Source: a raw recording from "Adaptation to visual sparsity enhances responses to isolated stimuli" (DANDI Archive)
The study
The authors use two-photon imaging of genetically targeted neurons in the optic lobe of living, head-fixed flies viewing light and dark patterns. They ask how ON (brightening) and OFF (darkening) motion-vision pathways adapt to stimulus sparsity, that is, whether contrast changes are rare and isolated or dense.

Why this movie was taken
It is one of many recordings covering several cell types (e.g. L5, Mi1, Tm1, T4/T5), and was not chosen for what it shows. A SPARC-labelled subset of direction-selective T4/T5 neurons expresses GCaMP6f (brighter = more calcium) in a female Drosophila, 2-7 days old (nSyb-PhiC31; R59E08 SPARC-D-GC6f; R42F06). One optical plane, 930 nm excitation. Top: background-subtracted fluorescence, fixed contrast. Bottom: difference from each pixel's clip median (grey none, white brighter, black dimmer), more smoothed. First minute of a 17 min recording; 195 frames, each averaging 4 raw frames, about 0.31 s apart at the stated 13 frames/s (the file also gives 3). Scale, stimulus identity and stimulus times are not recorded. Speckle is photon noise; paired black and white edges may be tissue motion, faint stripes stray stimulus light. No bleaching correction.

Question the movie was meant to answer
Does calcium change in the labelled T4/T5 neurons during the visual stimulation experiment, and if so where, when and in which direction?

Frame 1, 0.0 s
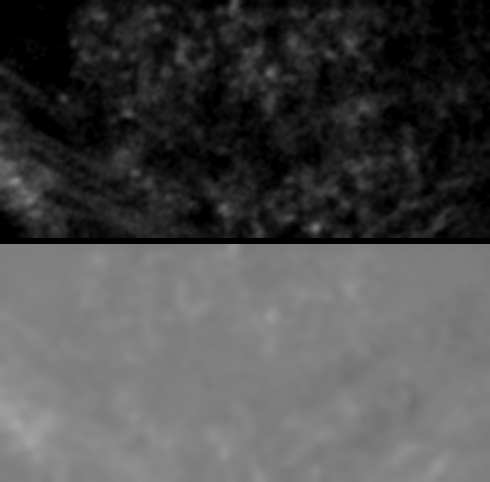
T4 and T5 are the fly's first strongly direction-selective neurons: T4 dendrites in medulla layer M10 compute motion of brightening edges, and T5 dendrites in lobula layer 1 compute motion of darkening edges. Each cell compares inputs from neighbouring columns (Mi1 and Tm3 among those driving T4; Tm1, Tm2, Tm4 and Tm9 driving T5) and sends an axon to one of four lobula plate layers, one per motion direction. Because each cell views a small patch of visual space, a moving pattern should raise calcium only in arbors whose location and preferred direction match it. SPARC labels only a random subset, which should help isolate single arbors. The experiment asks whether these responses rescale when contrast changes are rare rather than dense.

The labelled arbors are now close to rest. GCaMP6f, which is dim at low calcium, shows faint patchy neuropil with a few brighter puncta, probably terminals or dendritic tufts, and thin fibres that may be axon tracts along the lower margins. The difference panel stays near its median; the cluster at the left edge and scattered puncta sit slightly above it, which could be mild activity, early unbleached signal or small tissue displacement. Which neuropil layer this is cannot be told from the frame.

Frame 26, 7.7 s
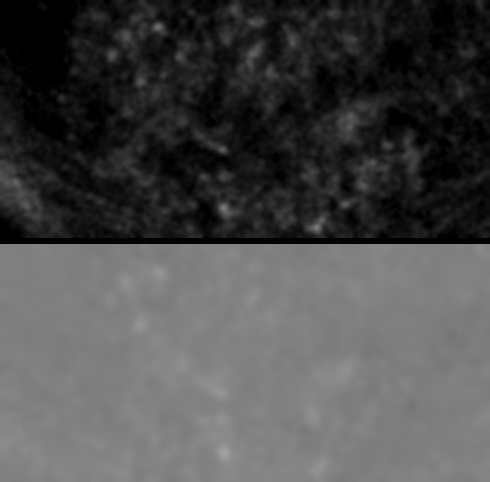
A few labelled T4/T5 arbors take up calcium and then clear it at different rates, while most of the neuropil stays near rest. By 1.2 s, a branched process, a compact tuft just below it and a separate cluster of puncta have brightened. The separate cluster fades within about 2.5 s, but the branch and tuft stay high through 3.7 s. The tuft then dims sharply by 5.2 s and partly recovers at 6.5 s, while the branch declines steadily, so they probably belong to different cells or to compartments with different drive.

GCaMP6f usually decays faster than this plateau, which suggests sustained or repeated calcium entry, probably through voltage-gated channels as excitatory input depolarises the arbor. Each branch brightens in place, which argues against tissue movement. Matching motion in small receptive fields could explain the sparse pattern, but spontaneous activity remains possible. The cluster at the left edge also falls after 3.7 s, along with nearby fibres, so a small focal shift or bleaching could contribute there.

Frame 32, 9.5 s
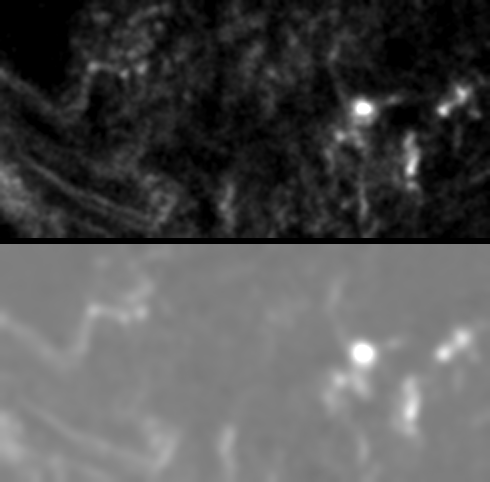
A second, much stronger wave of calcium entry recruits a different set of labelled T4/T5 arbors, while the earlier branch fades. The onsets are staggered: paired puncta at the far right rise first, by 8.6 s, along with a thin fibre at lower left. A round swelling and a neighbouring elongated process follow by 8.9 s, and a winding fibre with beaded endings appears at 9.2 s. The swelling climbs from near rest to display saturation in about 0.6 s, and all these structures are still bright at 9.5 s.

The winding fibre brightens along its visible length almost together, which suggests depolarisation opening calcium channels along it rather than calcium diffusing from one end. The lag between arbors would fit a moving edge crossing successive receptive fields, but staggered inputs or spontaneous activity could do the same. A slight focal shift may help reveal the thin fibres, since the background puncta also change; it explains less well the strong rise in the elongated process, already faintly visible at 7.7 s.

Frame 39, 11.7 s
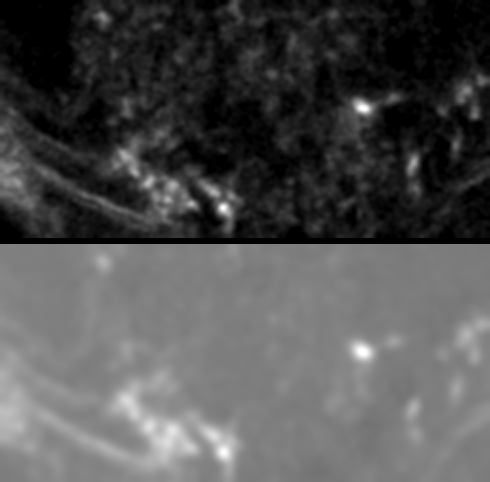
Calcium activity now passes to a new group of labelled T4/T5 arbors as the earlier set winds down. The elongated process falls first, from about 10.2 s. The round swelling holds near saturation to 11.1 s and then dims, so its drive probably lasted longer. The winding fibre dims by 10.8 s, returns weakly at 11.1-11.4 s and fades by 11.7 s. A punctum beyond its beaded endings follows a similar course: it rises with the fibre to 10.2 s, dips, peaks at 11.1 s and keeps about a third of its excess at 11.7 s. Two successive depolarisations of one cell would explain the match. A small spot beyond the round swelling also brightens briefly at 10.8 s.

The new group starts with a faint spot at 11.1 s. By 11.4 s a dense cluster of puncta and two fibres leading to it have lit up, and by 11.7 s activity extends to an adjacent tuft, in the place of the tuft active in the first seconds. The two fibres seem to reach different parts of the cluster, so these are probably two or more cells, each with its neurite and arbor depolarised together. This stepwise recruitment of neighbours would suit an edge crossing adjacent receptive fields, but without stimulus times that is a guess.

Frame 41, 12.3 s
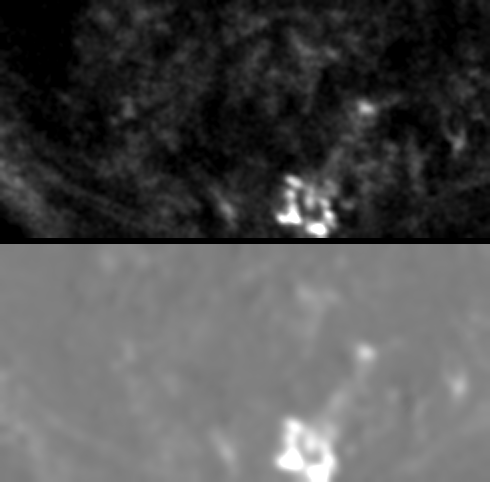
Calcium activity moves on again, from the cluster with two fibres, to the tuft beside it, to a new arbor further along the lower margin. The cluster and its fibres lose most of their signal by 12.0 s while the tuft stays bright. By 12.3 s the tuft has dimmed too, and the new arbor, only a few faint puncta at 12.0 s, has reached display saturation.

Its linked swellings rise together within about 0.3 s, so this is probably one cell's varicose arbor, perhaps an axon terminal, depolarised as a unit. A faint oblique process runs from it toward the round swelling, but that swelling is fading, so a shared cell is doubtful.

The ordered spread along one direction strengthens the idea of an edge crossing neighbouring receptive fields, though the stimulus remains unknown. Losses this fast suggest calcium entry stopped abruptly, but fibres at both margins also change, so a focal shift may exaggerate them.

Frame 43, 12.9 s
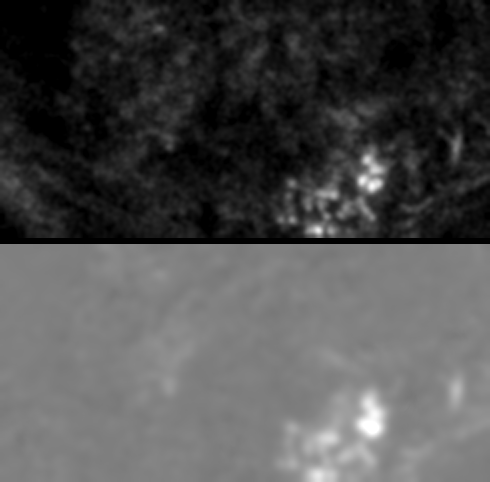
Calcium entry keeps passing to the next labelled T4/T5 arbor, roughly one step per 0.3 s frame. By 12.6 s the varicose arbor at the lower margin is losing signal along its outer side, while an adjoining set of swellings and a looped branch has lit up. By 12.9 s these too have dimmed, and a compact group of puncta further along, near rest at 12.3 s, is the strongest source. The sequence runs away from the earlier tuft, as neighbouring receptive fields crossed by one edge would predict; a wave of shared spontaneous input is less likely but not excluded.

The varicose arbor did not fade as a unit: its lowest swelling stayed saturated at 12.6 s, so it may contain overlapping cells rather than one, as I suggested. The oblique process now looks more like the neighbour's early rise than a link to the round swelling, which has faded. Fibres appearing at the right margin suggest a slight focal shift, too small to explain this ordered handover.

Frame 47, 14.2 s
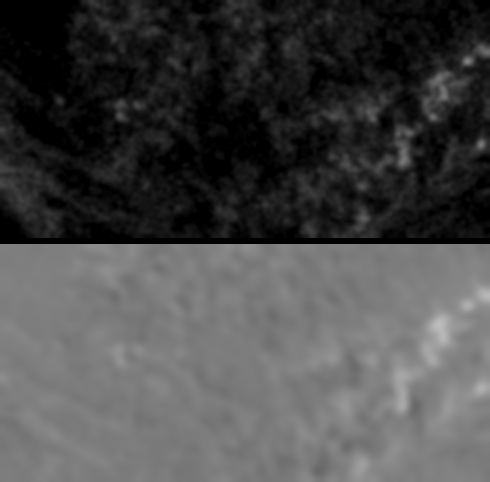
The calcium wave keeps travelling along the same line of labelled T4/T5 arbors, but it weakens and the responses now overlap. The compact puncta begin losing calcium by 13.2 s and are mostly dim by 13.8 s, a decay of under a second that fits GCaMP6f reporting the end of calcium entry. By 13.2 s a hooked process beside them has lit up, and it stays moderately bright through 14.2 s. A further arbor, barely visible at 13.2 s, is clear by 13.5 s and extends into more branches by 14.2 s, when a short row of beads beyond it also appears.

The continued order still favours an edge crossing neighbouring receptive fields, but the hooked process's persistence means the one-step-per-frame handover I described does not hold here. The weaker responses may reflect a poorer direction match, lower GCaMP6f expression or arbors partly out of plane. Brief blurring at 13.5 s suggests tissue motion, which could alter the apparent branch shapes but not produce this sequence.

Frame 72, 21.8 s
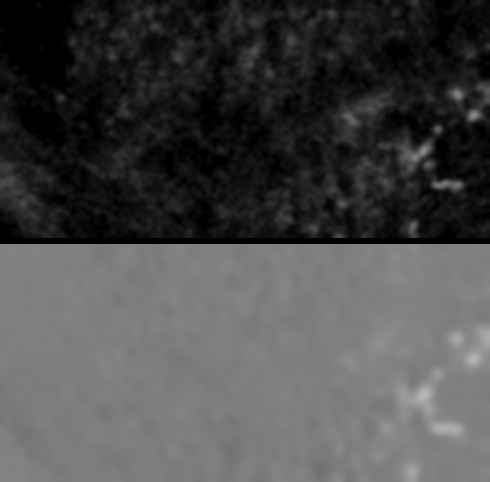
The labelled T4/T5 arbors stop passing calcium along a line: a few neighbours stay driven together for about 4 s, go quiet together, and then a different set turns on. By 15.4 s a branched arbor beside the hooked process is strongly active, along with puncta at the upper margin. The hooked process peaks at 16.0 s and stays high until about 18.5 s. The branched arbor meanwhile drops by about a third, and the upper-margin puncta nearly vanish at 16.6 s and return at 17.8 s. This only partly looks like alternation. Separate inputs could cause it, perhaps to cells with different preferred directions or receptive fields under repeated motion. But the branched arbor and upper puncta also jump together between successive frames near 15 s while the tissue is slightly displaced, so movement may contribute. The beaded row stays active throughout, so a single passing edge does not explain this phase.

The strong response of the hooked process makes low GCaMP6f expression an unlikely reason for its earlier weakness.

By 19.4 s these arbors are mostly dim, which suggests their drive ended. At 20.6 s a short fibre and two puncta at the far margin start to rise. By 21.8 s they are clear, joined by a forked process with beads beside that margin, probably other cells meeting a new stimulus phase, though spontaneous activity remains possible.

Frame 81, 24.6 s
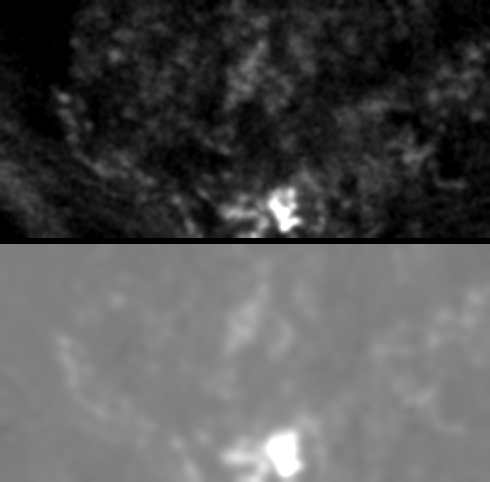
A new travelling wave of calcium entry begins at the end of the labelled T4/T5 neuropil opposite the far margin, as the forked process at that margin and its neighbours lose a drive that held until about 22.8 s. A spot and short fibre at the neuropil edge rise at 22.8 s, and by 23.4 s a beaded fibre there and a cluster at its lower end are active. The cluster and adjoining swellings peak at 23.7 s as the beaded fibre fades. Activity reaches a fibre further along the lower margin by 24.0 s, then a branched arbor that is strong at 24.3 s and saturates the display by 24.6 s.

The handover follows the path and direction of the wave at 11.4-12.9 s, about 12.3 s later and at a similar pace. This favours a repeated edge crossing successive receptive fields over uncoordinated spontaneous activity. The arbors lit along the path are not all the same as before, so the two passes probably drive partly different cells; T4 in one and T5 in the other would do that, but this is a guess. Fainter, diffuse patches deeper in the neuropil also shift in the same direction from 23.7 s, perhaps a second retinotopic layer or other compartments of the same columns. A slight focal shift may reveal some fibres, but cannot produce this sequence.

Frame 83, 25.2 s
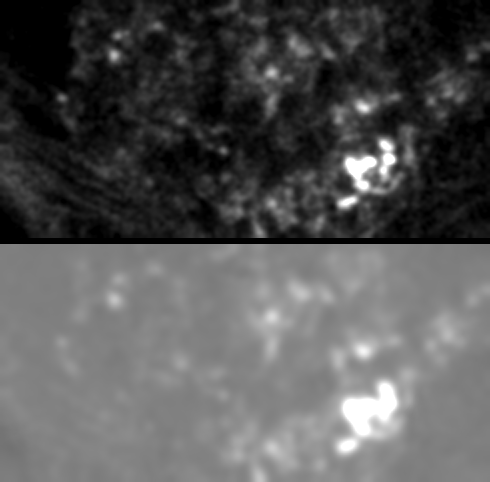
The wave of calcium entry moves on to the next labelled T4/T5 arbor. The branched arbor saturated at 24.6 s loses about half of its displayed signal by 24.9 s and keeps about a third at 25.2 s, a decline that the end of calcium entry could produce. Further along, a forked process and nearby puncta are already above rest at 24.9 s, and by 25.2 s they saturate, with a curved row of swellings beside them. They lie where the compact puncta responded at 12.9 s, again about 12.3 s later. These parts brighten in place, so this is probably strong depolarisation rather than tissue sliding. Whether they belong to one cell or several is unclear.

At 24.9 s no arbor is strongly active; sparse labelling may leave few responsive cells between the two. A short process beyond the new arbor, in the place of the hooked process, is already clear at 24.9 s and stays moderately bright at 25.2 s, so the order is not strict.

The round swelling active at 9-11 s brightens alongside the new arbor from its deeper position, perhaps because both view the same part of visual space. Scattered puncta near the opposite edge also appear while marginal fibres fade, so a focal shift may contribute there.

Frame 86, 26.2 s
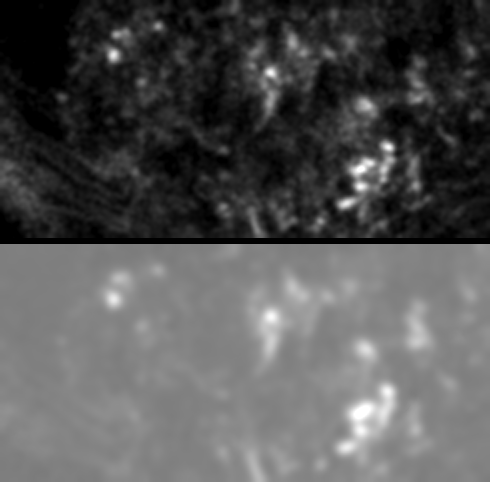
The drive to the forked process and its puncta weakens without ending, and no equally strong arbor takes over, so the calcium wave stalls here. The forked process dims from 25.5 s but keeps about 60% of its displayed excess from 25.8 to 26.2 s, with its brightest parts still at or near display saturation. The curved row of swellings beneath it has nearly vanished by 25.8 s, while the lowest punctum and uppermost bead stay bright. This uneven clearance suggests overlapping cells, or compartments in which calcium entry continues after it has stopped elsewhere.

Further along, a loose group of puncta and a thin process become clearer by 26.2 s, perhaps weakly driven next neighbours, but nearby fibres change shape and a focal shift explains them as well. The round swelling falls at 25.5 s with the forked process but partly recovers by 26.2 s, so the two do not share a single time course. A tailed process in mid-neuropil brightens gradually, and a pair of puncta near the opposite edge keeps gaining, so their inputs probably follow slower time courses.

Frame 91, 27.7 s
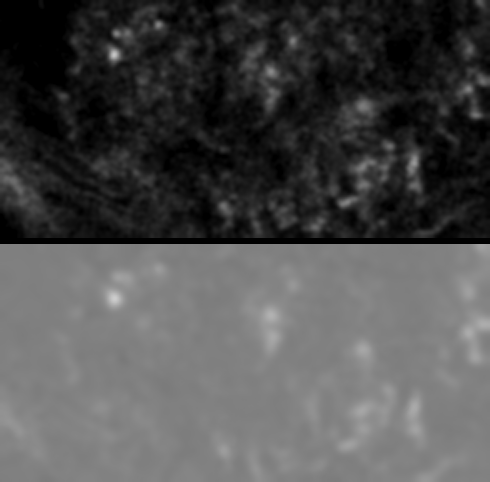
The remaining calcium drive to the labelled T4/T5 arbors ends almost together, and only a weak response appears further along. The forked process holds its signal to 26.5 s, drops sharply by 26.8 s, then fades slowly. The loose puncta beyond it nearly vanish in that same step, and the tailed mid-neuropil process also weakens. A common end to the visual drive is plausible. A focal shift may sharpen the drop, but the round spot above the forked process stays bright through 26.8 s and a distant pair of puncta peaks at 26.8-27.1 s, so signal loss is not uniform.

A branched group near the far margin emerges from 27.1 s and is clear by 27.7 s, while the elongated process beside the forked one gains slightly. The margin group could be the wave's next receptive field, weakly driven. However, a fibre along the lower margin also comes into view, so focus may contribute.

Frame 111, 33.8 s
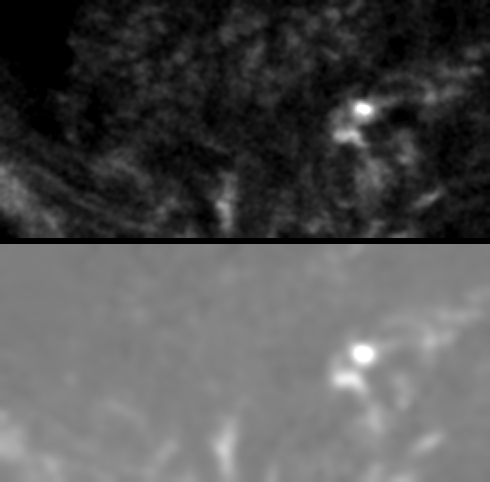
The labelled T4/T5 arbors first return almost to rest, then a new bout of calcium entry begins. The margin group, mid-neuropil process and forked process lose most of their excess signal by 29.8 s. A pair of puncta at the opposite end clears more slowly, over 2-3 s, so weak calcium entry probably lingers there. Only one lower-margin punctum clearly rises, by 29.8 s, and it stays modestly bright to 31.7 s. This shared lull suggests a blank, or motion few labelled cells prefer.

By 32.9 s, puncta and fibres near the far margin appear, and by 33.8 s a round swelling and the short process below it are strongly active, the swelling at display saturation. A faint patch already marked the swelling's place, so strong depolarisation there is likely. The margin-then-swelling order resembles the onset near 9 s, perhaps a repeated stimulus. However, fine puncta vanish and fibres change shape across the neuropil at 33.8 s, so tissue movement probably contributes to the weaker new structures.

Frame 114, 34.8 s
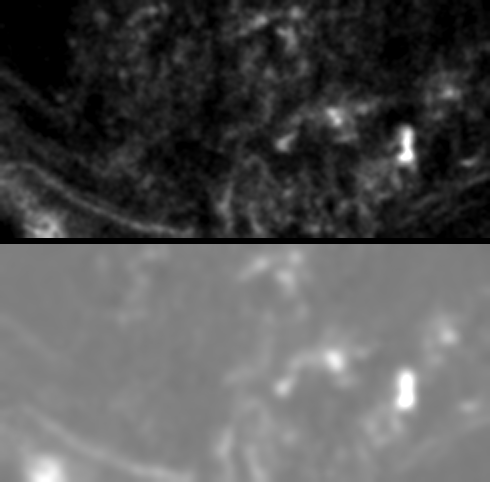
Calcium entry spreads from the round swelling to neighbouring T4/T5 processes in two directions, so this bout is not a single-file handover. By 34.2 s a second swelling beside the first saturates the display along with the short process below. By 34.5 s the first swelling and the short process have lost much of their signal, while a small punctum on a faint curved process lights up beyond the second swelling. All of these have weakened by 34.8 s. A process on the far-margin side, faint at 34.2 s, instead climbs to saturation. It lies where the hooked process was driven at 13-19 s, beside but not on the elongated process active near 9.5 s, so it is probably the hooked process again.

One edge crossing a simple row of receptive fields does not explain that late rise; cells with different preferred directions, or T4 and T5 cells responding to opposite-polarity edges, might. The hooked process also outlasted the edge-like handover at 14-19 s, so a slower or more sustained input to this cell is another reading.

Marginal fibres and deeper puncta emerge together at 34.8 s, perhaps active neurites, or a focal shift that may exaggerate the latest losses and gains.

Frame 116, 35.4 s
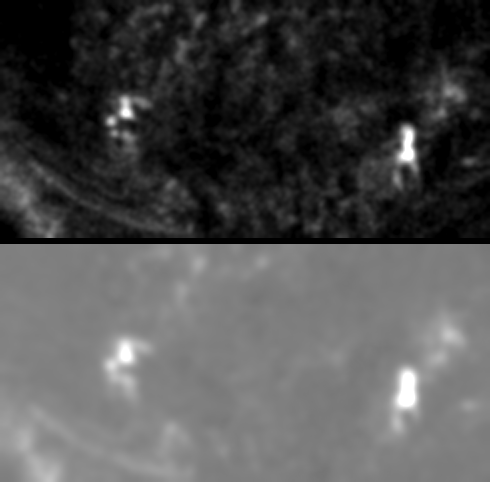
Calcium entry now jumps across a quiet stretch of neuropil to a new labelled T4/T5 arbor, while the hooked process stays strongly driven. The round swelling and the punctum on the curved process lose most of their signal by 35.1 s and are near background by 35.4 s. The new arbor, well beyond that punctum, goes from no visible response at 35.1 s to saturated puncta with short side branches at 35.4 s, so depolarisation probably opened its calcium channels throughout almost at once.

Fainter deeper puncta also shift toward the new arbor's side, so one edge crossing successive receptive fields, with few labelled cells in the gap, becomes more plausible for this part of the bout. The hooked process does not follow that handover: it stays saturated and shows two thin branches below, perhaps its own neurites, which suggests separate, longer-lasting drive. The cluster and tract fibres at the margin nearest the new arbor peak at 35.1 s, just before it, and weaken by 35.4 s. They could be neurites of active cells, or a focal shift could have exposed them; neither would account for so bright a new arbor.

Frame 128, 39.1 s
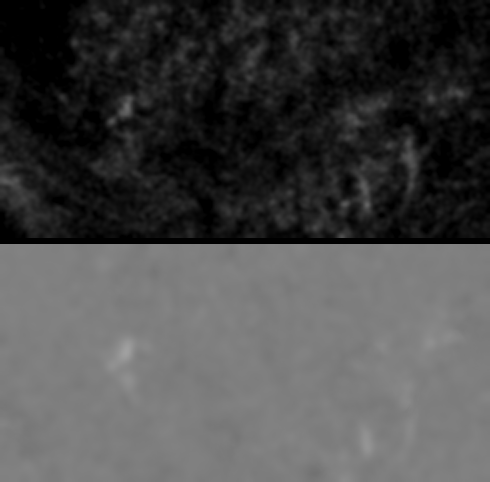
The labelled T4/T5 cells lose their strong calcium drive, and only a weak response appears further along. The hooked process falls from near saturation after 36.0 s and is clearly dimmer at 36.6 s. It recovers at 37.2 s along with the nearby far-margin puncta, then drops to a faint strand by 37.8 s. The distant arbor gains further to 35.7 s, loses over half of its excess by 36.0 s, recovers slightly near 36.9 s and then fades slowly, remaining a little above its median at 39.1 s. A tail of over 3 s is longer than GCaMP6f decay alone should leave, so weak calcium entry or slow clearance probably persists there.

The recovery at about 37 s in two separated arbors could be a second, weaker input reaching both. However, a curved fibre running from the hooked process toward the lower margin appears at the same moment, and a focal shift could expose it. That fibre stays visible to 39.1 s as the process dims, and may be its neurite. A winding fibre near the opposite margin brightens at 35.7-36.0 s with a punctum beyond its endings. The same pair was active together near 10 s, so calcium entry in one cell is more likely than tissue movement, and it may be the last step of the handover away from the far margin.

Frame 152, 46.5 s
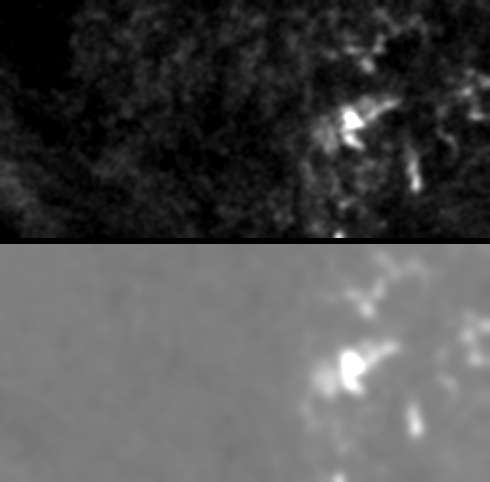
The labelled T4/T5 cells rest for about 5 s, then a new bout of calcium entry begins at the far margin. The distant arbor's tail is gone by 40.3 s, and only weak changes, which a focal shift could explain, occur until 44.0 s. By 45.2 s a short curved process beside the far margin brightens. By 45.5-45.8 s a branched, beaded arbor at the margin and the lower end of the elongated process are active too. By 46.2 s a swelling and the short process below it saturate, beside an oblique branch, and at 46.5 s they remain bright with a beaded chain near the upper margin.

The saturated swelling sits between the round swelling and its neighbour of 34.2 s, so it is probably another process in the same group rather than the one seen before. The opposite half stays quiet, which argues against whole-tissue movement, although paired edges at 45.2 s show some motion.

Onsets near 8.6, 20.6, 32.9 and 45.2 s fall about 12 s apart, and each starts at the far margin. That regularity favours a timed visual stimulus over spontaneous activity and suggests the intervening lulls are gaps in effective drive.

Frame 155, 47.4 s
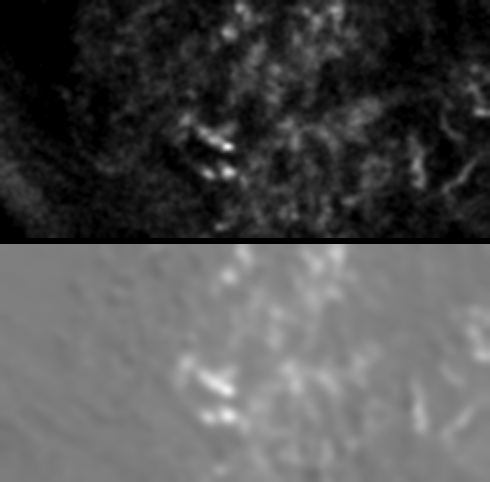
A wave of calcium entry runs through the labelled T4/T5 arbors away from the far margin, one neighbour per 0.3 s or so. By 46.8 s the saturated swelling has shrunk to a smaller bright punctum while adjoining lobes, joined by a bridge, light up beyond it. By 47.1 s this chain is fading and a faint curved process past its end has risen; by 47.4 s the chain is mostly dim and paired elongated puncta further along are strongest.

The upper-margin puncta advance in the same direction over the same second. Two separated rows moving in step suggest a shared, extended edge crossing two retinotopic layers or compartments. Fluorescence left behind fades in place, which argues against sliding tissue, although a fibre appearing near the far margin suggests a slight focal shift.

The swelling–neighbour–distant-arbor order and pace resemble 33.8–35.4 s, strengthening the case for a repeated stimulus, though here intermediate arbors respond and the gap is smaller.

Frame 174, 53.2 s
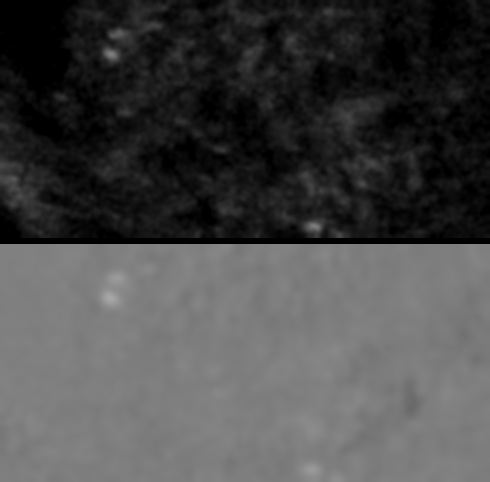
The calcium wave takes one more step and dies out at the end of the neuropil opposite the far margin, leaving a few slower T4/T5 signals before a new lull. A bushy group of puncta beyond the paired elongated ones lights up at 47.7 s and is nearly spent by 48.3 s. The paired puncta lose most of their signal by 48.0-48.3 s, when a faint arc of puncta appears at the opposite edge. Lower puncta on the edge peak at 49.2 s, as an edge reaching the last labelled receptive fields would predict.

The tailed mid-neuropil process brightens by 47.7 s as the wave passes, but stays active to about 49.5 s and then fades over about 2.5 s, which suggests sustained drive or slow clearance. If it is the process seen at 26 s, it followed waves running in opposite directions, so its drive may not depend on that motion axis alone.

A separate punctum group near the opposite edge rises by about 50.5 s, and a pair in it remains at a similar level to 53.2 s, with a lower-margin punctum. Similar late signals at 27-31 s make locally prolonged calcium entry plausible. The elongated far-margin process falls below its median, which could be focal shift or bleaching, so it is not evidence of inhibition.

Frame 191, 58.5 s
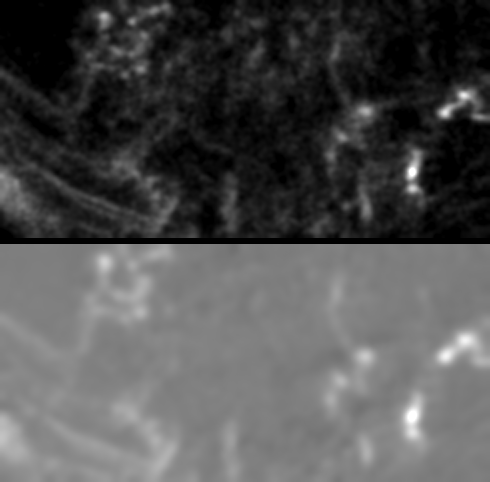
The labelled T4/T5 cells finish their lull and enter a new bout of calcium entry that starts at the far margin and reaches the other end of the neuropil within about a second. The late pair of puncta fades by 56.0 s, and one punctum beneath it is briefly active at 56.0-56.6 s. The elongated process and a curved fibre below it then rise by 57.5 s. The far-margin puncta and tract-like fibres follow at 57.8-58.2 s. By 58.5 s the elongated process saturates the display, and the round swelling, the winding fibre and a puncta cluster at the opposite end are active.

This is largely the set of arbors and fibres that responded together at 9-10 s, about 49 s earlier, or four of the 12 s intervals. A timed cycle of about four stimuli returning to its start is a simple reading. The breadth still does not fit one narrow edge; wide-field motion or a periodic pattern might drive many receptive fields almost together.

The tract and winding fibres appear with the same arbors in both bouts, although the tissue was displaced slightly in opposite directions. They are therefore probably neurites of active cells, and a focal shift, though possible, is not needed to explain them. The elongated process's recovery makes bleaching an unlikely cause of its earlier dip.

